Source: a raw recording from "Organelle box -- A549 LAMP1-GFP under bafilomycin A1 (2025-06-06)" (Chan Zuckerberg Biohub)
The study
Live human A549 lung adenocarcinoma cells, with LAMP1 (a lysosome marker) endogenously tagged with GFP, were given bafilomycin A1 (5 or 50 nM), which blocks lysosomal acidification, or vehicle (DMSO), and imaged in 3D four times on a spinning-disk confocal, starting about 3 h or 20 h after treatment. There are nine fields per condition; fields of one well may overlap and are not independent replicates.

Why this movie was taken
It is one field of the condition with 50 nM bafilomycin A1 given 20 h before the first frame (well 03, uninfected). Top left: LAMP1-GFP. Top right: brightfield, one plane. Bottom left: nuclear stain. Bottom right: merge, GFP green and nuclei magenta. Only four frames, at 20, 21.65, 22.65 and 23.65 h after treatment; 0.349 µm per pixel. Cells can move, divide or detach unseen between frames. GFP is a maximum projection that may not span the whole cell depth. Fluorescence is shown at fixed contrast with gamma 0.7, and the brightest parts can saturate. Bleaching, drift and focus are not corrected. There is no frame from before treatment, and the field was not chosen for what it shows.

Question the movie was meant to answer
How is LAMP1-GFP distributed in cells after 20 h in 50 nM bafilomycin A1, and do its pattern, the nuclei or the cells change over the next few hours?

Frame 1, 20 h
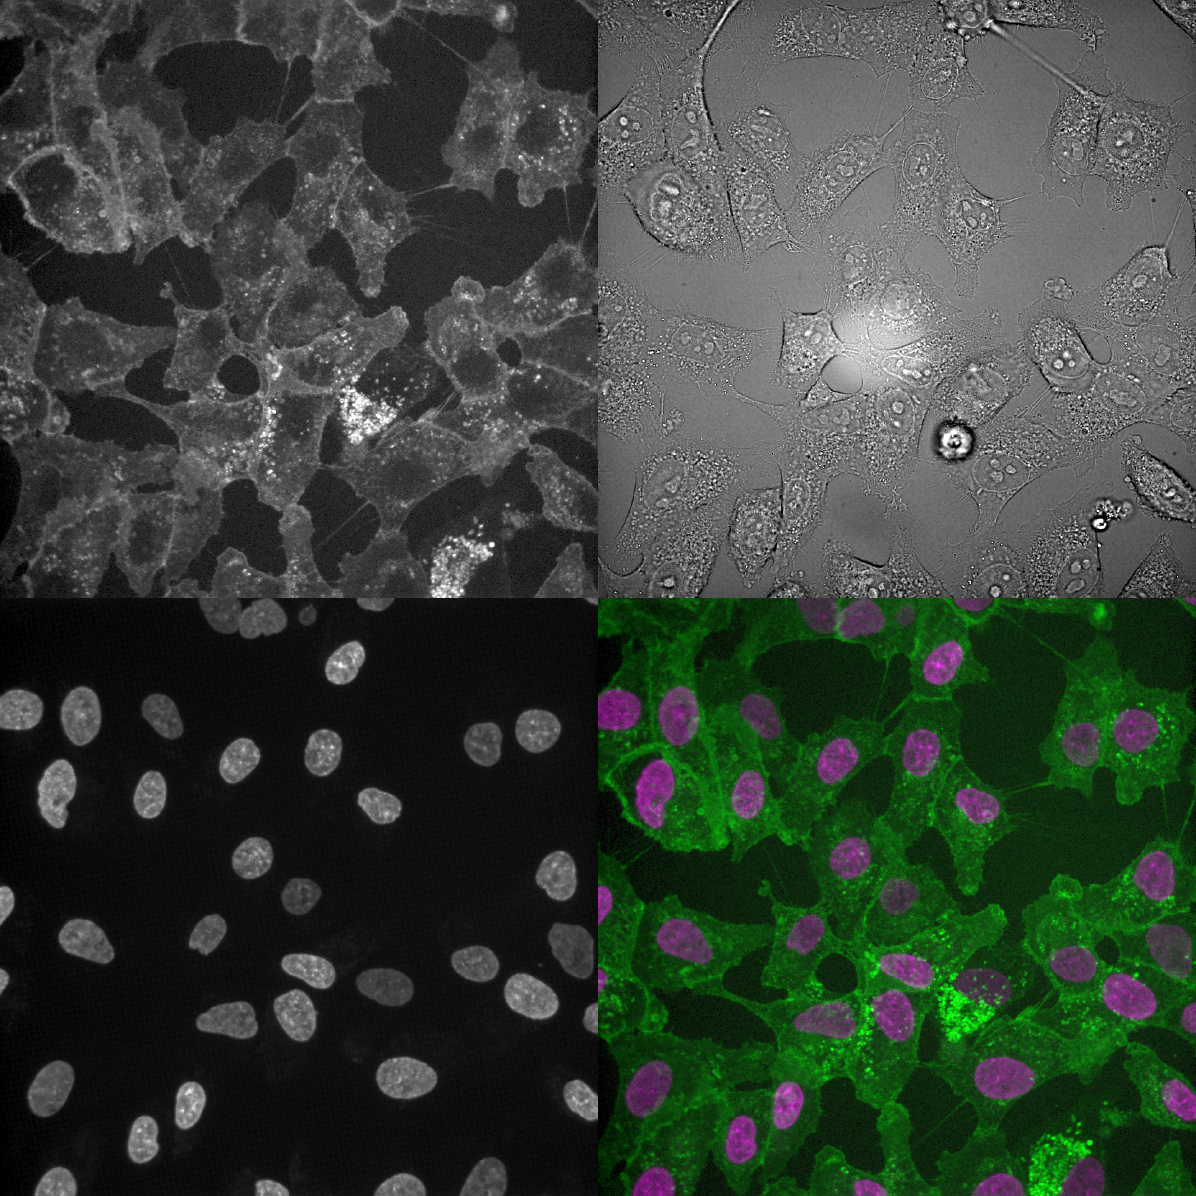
These A549 cells carry GFP on their own LAMP1, a heavily glycosylated membrane protein of late endosomes and lysosomes. New LAMP1 leaves the Golgi and reaches lysosomes directly or, in HeLa cells for the most part, by way of the plasma membrane and endocytosis [PMC13193097]. There the V-ATPase pumps in protons, and the acid activates hydrolases that digest endocytic and autophagic cargo. Bafilomycin A1 blocks that pump, so the experiment asks where LAMP1 goes when lysosomes cannot acidify; in PC-3 cancer cells, V-ATPase inhibitors make LAMP1 lysosomes larger and more numerous [PMC5703614].

After 20 h, most cells show LAMP1 along their edges and thin processes and as a haze over the cell body, with only scattered puncta. Much of it therefore appears to lie at the plasma membrane. A vehicle field at the same time looks different: nearly every cell gathers bright LAMP1 puncta beside the nucleus, with a faint surface. Bafilomycin has thus probably shifted LAMP1 outward, perhaps through lysosome exocytosis or recycling of endocytosed LAMP1. Two cells differ sharply, packing bright LAMP1 vesicles beside the nucleus with very little edge or haze signal. Their vesicles are about as wide as those elsewhere, so these cells differ mainly in where they keep LAMP1 and how much.

The population is not collapsing: most cells remain spread and attached, with granular cytoplasm, clear nucleoli and smooth oval interphase nuclei. A few nuclei are indented, and no mitotic figure is evident. One compact refractile body holds no stained nucleus, so it is more likely debris or a cell fragment than an intact dead cell.

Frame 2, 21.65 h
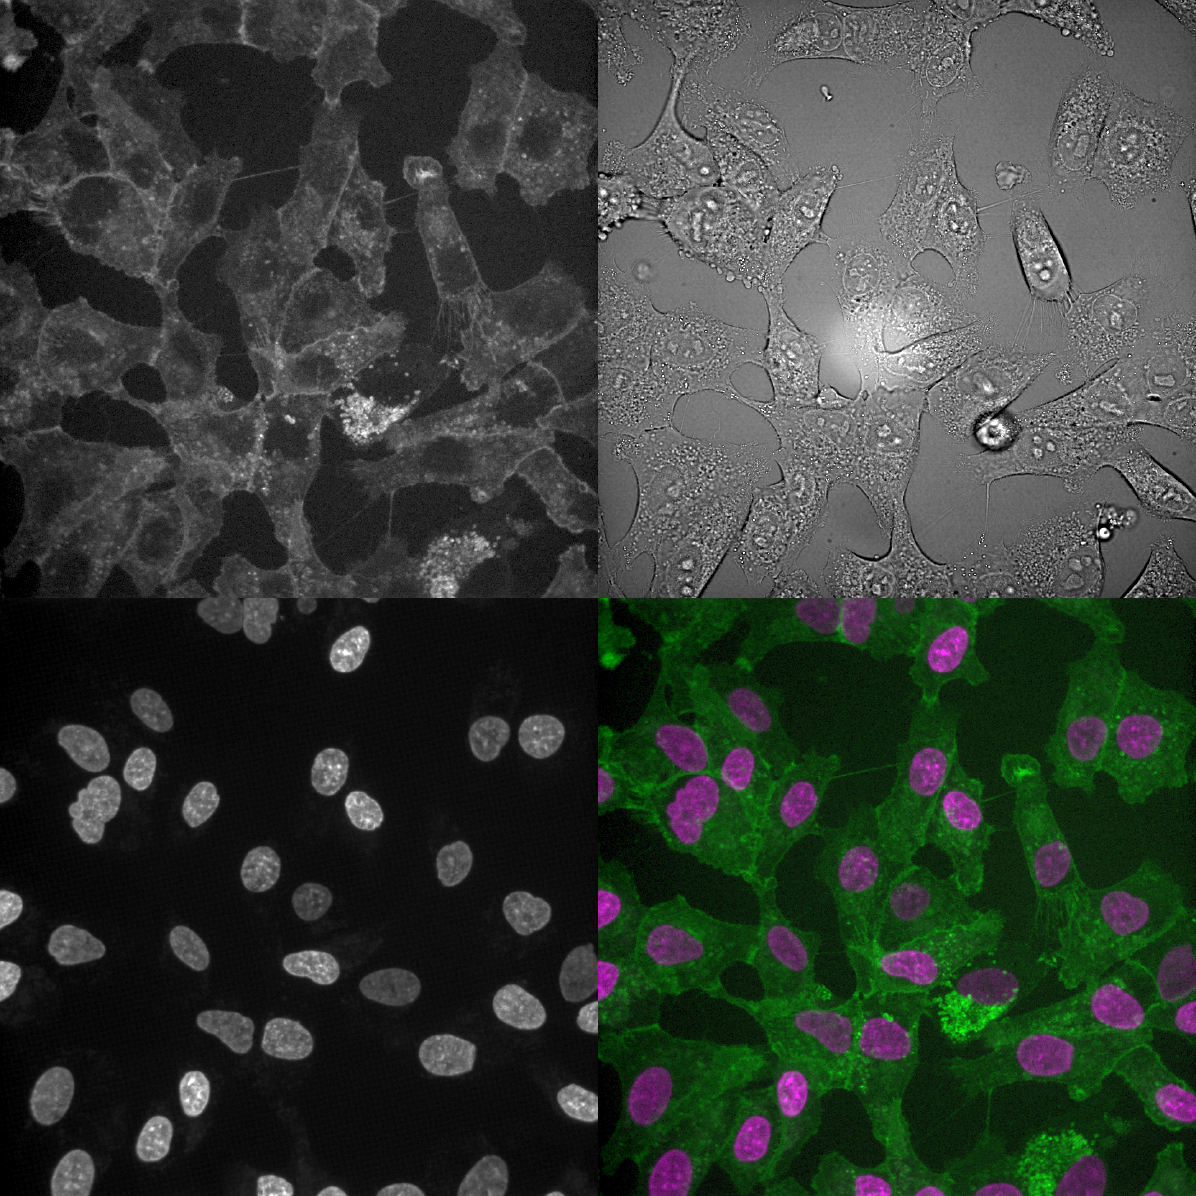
The cells are still crawling 20 h or more into V-ATPase block, so their cytoskeleton and energy supply are not failing. One cell right of centre has left its neighbours: its nucleus, recognisable by three bright nucleoli, has advanced about 36 µm, at least 0.35 µm per minute. LAMP1-GFP outlines a ruffled tip at its front and a fan of retraction fibres behind, where adhesions are probably releasing slowly as the rear contracts. Neighbouring cells have rearranged too. A taut process that linked a cell at the field's edge to a distant pair has gone, and small blebs line a few cells, where cortex and membrane have probably parted locally under contraction. Blebbed cells also occur under vehicle, so this need not be a drug effect. A large nucleus among the rearranged cells, indented before, is now clearly multilobed; squeezing during movement could fold it, as could rotation of an already irregular nucleus. The chromatin shows no condensation into mitotic or apoptotic bodies.

LAMP1 puncta are dimmer and fewer in most cells, while edges remain outlined. The two vesicle-packed cells keep their clusters, but fainter. Puncta have lost about a third of their contrast, edges over a quarter and the haze about a fifth. Lysosomes may be losing LAMP1 or fusing with the plasma membrane, but edges do not brighten to match, and vehicle cells fade too, so bleaching and focus are the simpler explanation.

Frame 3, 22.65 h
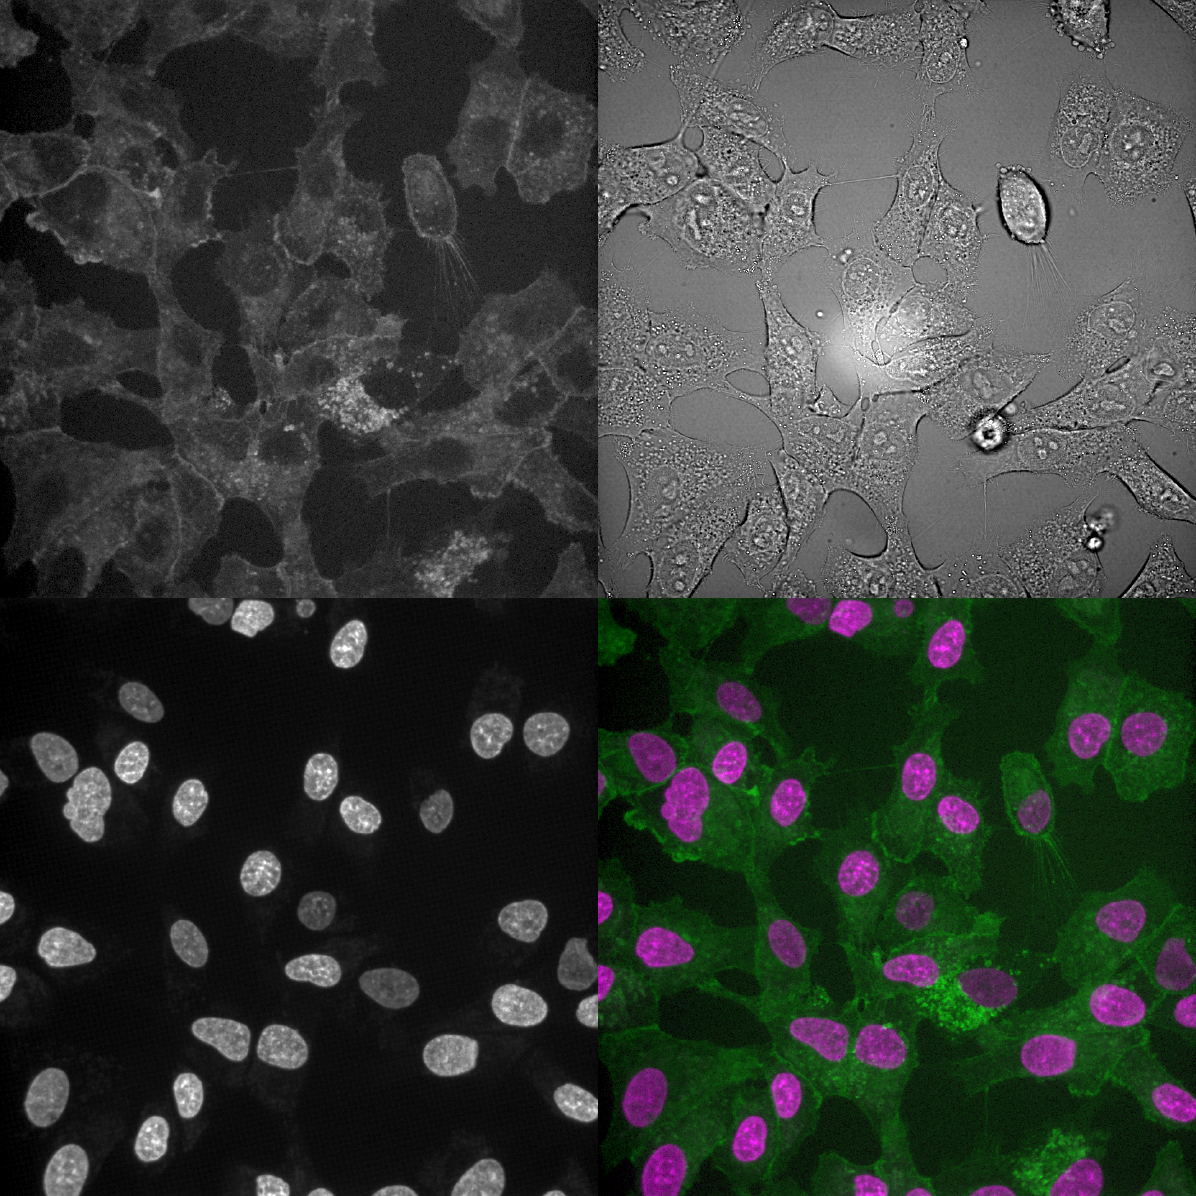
The crawling cell has pulled in its rear faster than it extended its front. The cell body has shortened by about 40%, its nucleus has moved about 19 µm forward, and the ruffled tip has given way to a few small blebs while the leading end sits about where it was. LAMP1-GFP now marks longer retraction fibres, membrane tethers still held by old adhesions. Actomyosin contraction probably drove this, leaving the cell thicker and more refractile. Its nucleus occupies about a fifth less area and stains weakly on one side, as if rounding or tilting within the thicker cell. Without condensed chromatin this is not visible mitotic rounding or apoptosis, though partial detachment or early damage is possible. A second cell, at the field's edge, has also drawn into a compact, refractile, blebbing body, so the contraction is not unique.

In the central vesicle-packed cell, the LAMP1 vesicles have spread from a tight clump into a looser field beside the nucleus, covering roughly 45% more area, so they can still be repositioned, perhaps along microtubules, or carried by a change in cell shape. LAMP1 is dimmer again, while most nuclei stain brighter. Vehicle cells show the same opposite trends, so neither needs a drug effect; bleaching and continued dye uptake would explain both. The multilobed nucleus keeps its lobes, making a brief squeeze less likely.

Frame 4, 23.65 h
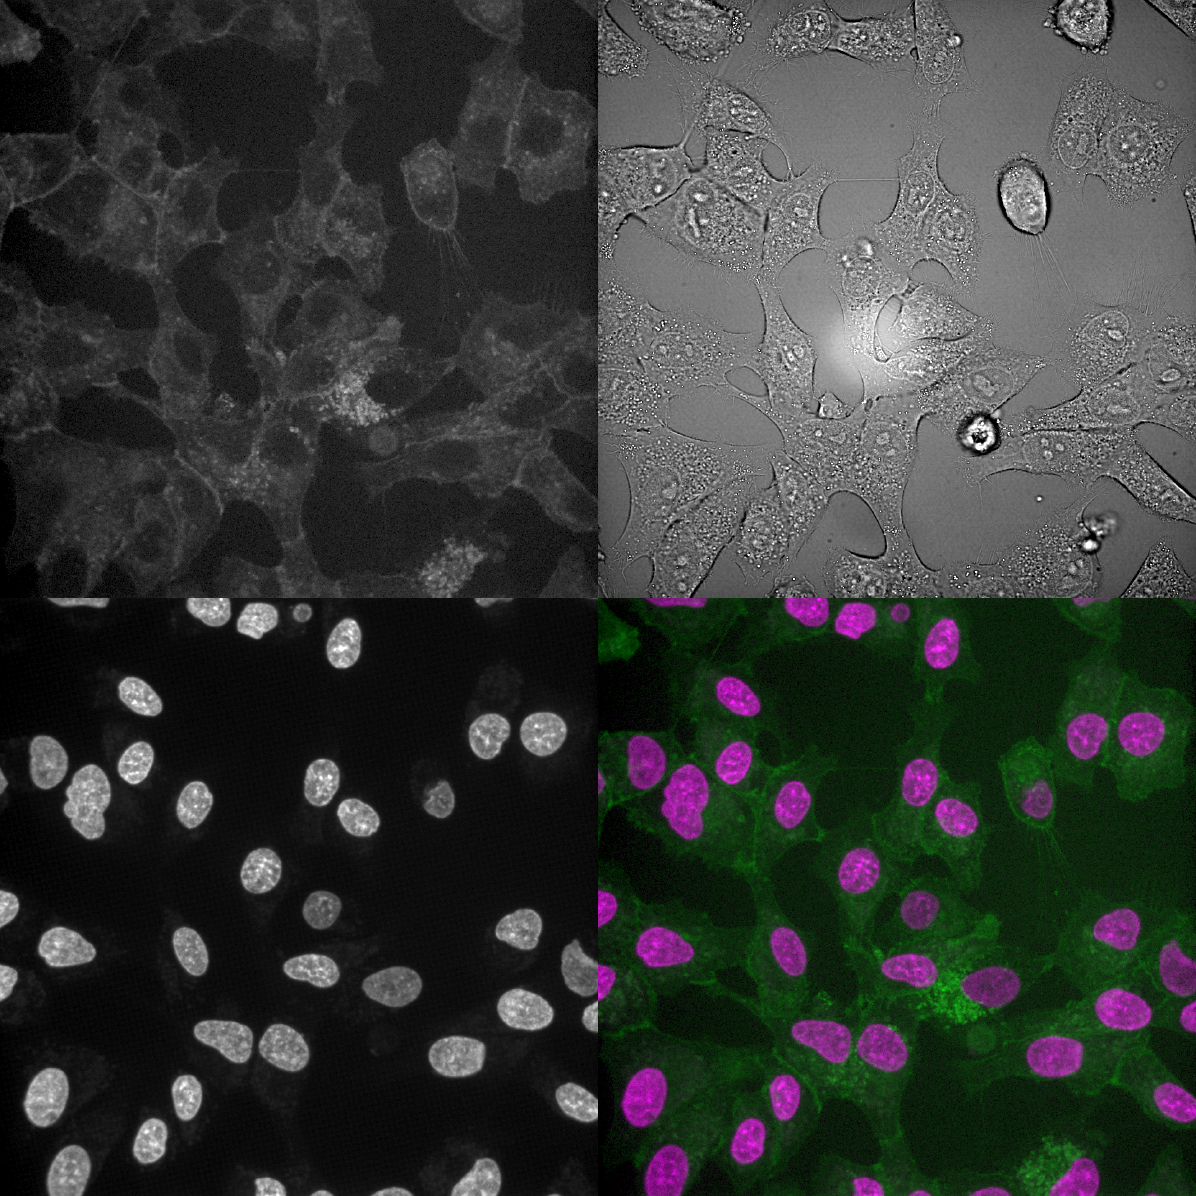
The population has largely settled: most cells keep their shapes and neighbours, so 23 h of V-ATPase block is not producing visible collapse in this field. The retracting cell has slowed, its nucleus moving only about 4 µm against about 19 µm in the previous hour. It stays compact and refractile, and its retraction fibres remain anchored but carry fainter LAMP1. Its nucleus has shrunk further in outline, and the side that was already pale is now a ragged notch without condensed fragments, perhaps from cytoskeletal or vesicle pressure in the thickened cell, or early damage. Vehicle cells that round up at this time also show notched nuclei, so the notch seems to go with rounding rather than with the drug. The contracted cell at the field's edge is now rounder and still blebbing, and may be detaching.

Both vesicle-packed cells still hold their LAMP1 clusters beside the nucleus, the central one drawn partly together again, so these compartments persist for hours rather than dispersing. LAMP1 has dimmed again at edges, puncta and haze in nearly equal proportion, without visible transfer from one to the other, which fits bleaching better than lysosome exocytosis. Several previously dim nuclei stain brighter, probably continued dye uptake or a focus shift. The multilobed nucleus is unchanged, so its lobes are a lasting shape, and no mitotic figure is evident.

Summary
LAMP1 is made in the secretory pathway and reaches lysosomes directly or through the plasma membrane. The V-ATPase acidifies lysosomes so that hydrolases can digest cargo, and bafilomycin A1 blocks that pump. At 20 h, most A549 cells carry LAMP1-GFP along their edges and as a haze with scattered puncta, while two cells pack bright LAMP1 vesicles beside the nucleus and show little elsewhere.

The cells remain mechanically active. Neighbours rearrange by 21.65 h, when one elongated cell has advanced about 36 µm with a ruffled tip and trailing retraction fibres. By 22.65 h it has contracted, its nucleus moving about 19 µm, and at 23.65 h it stays compact with a notched nucleus. A second cell, at the field's edge, also contracts and blebs from 22.65 h. The central vesicle cluster loosens at 22.65 h, yet both clusters last to the end.

LAMP1-GFP dims at edges, puncta and haze, most simply through bleaching, though LAMP1 loss or focus could contribute. Many nuclei stain brighter, probably from dye uptake or focus. Vehicle cells show both trends. No mitosis or widespread death is evident.

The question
The movie answers this partly. The 20 h frame shows LAMP1 mostly at cell edges and as haze, with sparse puncta in most cells and dense perinuclear vesicles in two. Two other fields of this well look alike, whereas vehicle fields from two wells (3 h and 20 h) show dense perinuclear puncta in nearly every cell. Punctate signal is about 26% of cellular LAMP1-GFP here against about 44% with vehicle. Bafilomycin is therefore the likely cause of the outward pattern, though one 50 nM well and one vehicle well at 20 h cannot exclude a well effect. Across all four frames that pattern broadly persists while GFP fades, so puncta become hard to count. Puncta and edges lose slightly more than the haze by 21.65 h, and all then fade together, so true redistribution cannot be separated from bleaching and focus.

Most nuclei stay oval and uncondensed; one indented nucleus appears multilobed from 21.65 h, and another pales on one side at 22.65 h and is notched at 23.65 h. Cells move and rearrange, mainly by 21.65 h, and two have contracted by 22.65 h. These changes cannot be assigned to bafilomycin: lobed nuclei and blebs also occur with vehicle, and in the 20 h vehicle field many cells round up by 22.65 h.

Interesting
Two cells keep dense LAMP1 clusters with almost no surface signal among neighbours showing the reverse. They may retain LAMP1 in lysosomes, carry more undegraded cargo, or belong to a subclone expressing or sorting it differently. Similar cells appear in the 5 nM field and another 50 nM field. I am confident of the difference, not its cause. Stain for LC3, p62 and total and surface LAMP1, and measure lysosomal pH cell by cell.

LAMP1 marks the retraction fibres at 21.65–23.65 h, and a thin thread spans a gap between two cells over the same frames. Surface LAMP1 could simply coat these processes, or the thread might carry cargo like a tunnelling nanotube. I am confident of the signal but unsure of its function. Stain surface LAMP1 without permeabilization, label actin, and image faster to look for moving vesicles.

The multilobed nucleus keeps its lobes for two hours, outlasting a brief squeeze. It might follow an earlier failed division or a lamina defect, or lie beside crowded organelles. Lobed nuclei in vehicle fields suggest it may be ordinary for this line. I am confident it persists, but the cause is a guess. Stain lamin and centrosomes, measure DNA content, and compare frequencies across more vehicle fields.

